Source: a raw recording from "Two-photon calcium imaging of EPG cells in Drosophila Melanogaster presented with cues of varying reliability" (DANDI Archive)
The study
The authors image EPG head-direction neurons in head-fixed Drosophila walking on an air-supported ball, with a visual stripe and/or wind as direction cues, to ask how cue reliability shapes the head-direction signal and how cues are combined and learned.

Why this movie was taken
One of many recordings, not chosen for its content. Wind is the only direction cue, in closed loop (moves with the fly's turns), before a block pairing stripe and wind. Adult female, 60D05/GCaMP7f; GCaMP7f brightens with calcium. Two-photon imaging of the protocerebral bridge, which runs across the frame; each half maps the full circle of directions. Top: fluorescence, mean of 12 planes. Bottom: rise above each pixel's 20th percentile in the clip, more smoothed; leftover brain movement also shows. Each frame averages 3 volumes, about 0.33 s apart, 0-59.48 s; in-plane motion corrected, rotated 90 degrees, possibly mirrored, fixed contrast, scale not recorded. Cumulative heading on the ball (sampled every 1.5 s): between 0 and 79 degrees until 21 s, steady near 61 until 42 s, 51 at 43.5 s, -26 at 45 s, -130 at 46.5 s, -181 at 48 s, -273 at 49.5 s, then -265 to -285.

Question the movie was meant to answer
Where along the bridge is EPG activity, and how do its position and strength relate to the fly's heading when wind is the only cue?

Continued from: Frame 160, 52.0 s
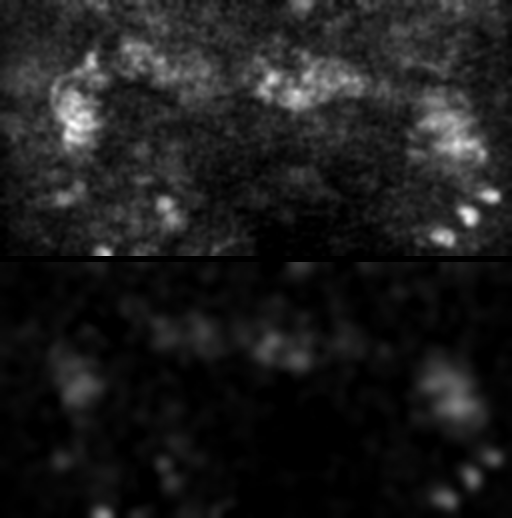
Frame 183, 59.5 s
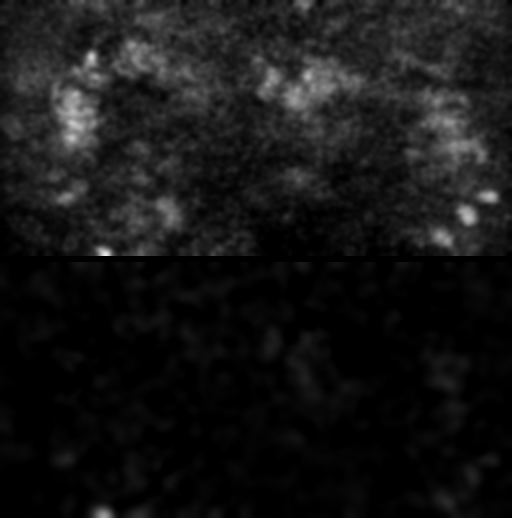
The compass bump swings back a little along the path of the turn, returns, and then fades into its quiet state. From 52.3 to 53.0 s EPG axons in the lowest part of the right-hand lateral end strengthen and those around the midline stay active, while the left-hand descending axons and the more lateral of the right-hand medial group lose calcium. Both copies therefore shift back by roughly a glomerulus. Heading reads -265 degrees at 52.5 s and -284 on either side, so a small turn and return probably drives this, although the bump swings further than the 19 degrees recorded; a slight brain movement near 53 s adds some uncertainty.

By 53.3-53.6 s the left-hand descending axons and the medial right half have recovered, left-hand axons near the midline go quiet, and the bump sits at the cut again. From 54.6 s all three patches fade in place, and their rise signal is almost gone by 58.2 s. Calcium can clear here in under a second, so a fade of several seconds probably reflects declining drive, perhaps as walking stops.

Raw fluorescence remains brightest in the left descending end and right medial axons, as in the first quiet. This fits a weak bump kept near its earlier position after almost a full turn. The lateral right end has also dimmed, so I relied too much on it at 52 s to resolve the remaining 14-34 degrees.

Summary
EPG neurons carry the fly's heading as one bump of calcium on a ring, repeated in each half of the bridge. Both copies moved the same way throughout, and activity passed between neighbouring glomeruli. At the cut in the circle, the bump left one end of a half as it entered the other (11-20 s and 48-49 s). In the first 6 s the bump shifted about three glomeruli relative to its start, with little matching turn. From then until about 22 s it moved back and forth with the fly's small turns. It faded from about 22 s, largely in place, and stayed quiet until about 40 s while heading held near 61 degrees. From 40.9 s it strengthened at its old position, then swept almost once round the ring during the turn (43-49.5 s), brightest near 46 s. It weakened by 52 s, swung briefly back and returned (52.3-53.6 s), and was almost gone from the rise signal by 58.2 s. In other work, turning signals move the bump, while excitation and inhibition keep it compact. These processes probably act here, but were not measured.

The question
Largely answered for position. After 6 s the bump followed heading to within about 20 degrees on average: it reached its extremes as heading peaked at 79 degrees (12 s) and 75 (18 s), and followed the large turn with an overall gain near one, moving ahead by some 20-45 degrees near 45 s and closing the circle by 49.3 s, about 320 degrees into the turn. Falling heading moved both copies rightward in this view. Before 6 s position and heading disagreed by up to about 100 degrees, and the gap closed while heading changed little, so the compass drifted or was re-anchored. Strength was high during the turn and low during steady heading (37.3 s, 59.5 s), as in other work where the EPG bump grows with turning speed (PMC12724720). The link is loose, because the bump strengthened before the large turn. Wind moved with the fly, so its role cannot be separated from self-motion.

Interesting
First, the early realignment (2-6 s): the bump moved about 140 degrees while heading rose about 40 at most, then kept one offset for the rest of the clip. I am confident of the mismatch, but not whether wind pulled the bump into line. Jumping the wind direction and watching the offset would test it.

Second, the bump recovered at 40.9-43.1 s, largely before the reported turn, which could reflect arousal or walking onset, and a weak heading memory may have persisted through the quiet. Recovery in place supports this. Dimming of the same axons once the bump had left fits too, but inhibition below resting calcium could also explain it. In another recording from this fly, with stripe and wind, the quiet bump again lay where heading predicted, but in nearly the same glomeruli, so uneven labelling is not excluded. I am moderately confident. Quiet periods at different headings, with a calcium-insensitive marker and walking speed, would separate these.

Third, the two copies changed strength unequally: the right-hand one brightened sharply at 46.1 s while the left-hand one did not. That other recording shows the same inequality in these glomeruli while heading rises rather than falls, so labelling or sampling is more likely than an effect of turn direction. I am fairly sure. Normalising each glomerulus to such a marker would settle it.

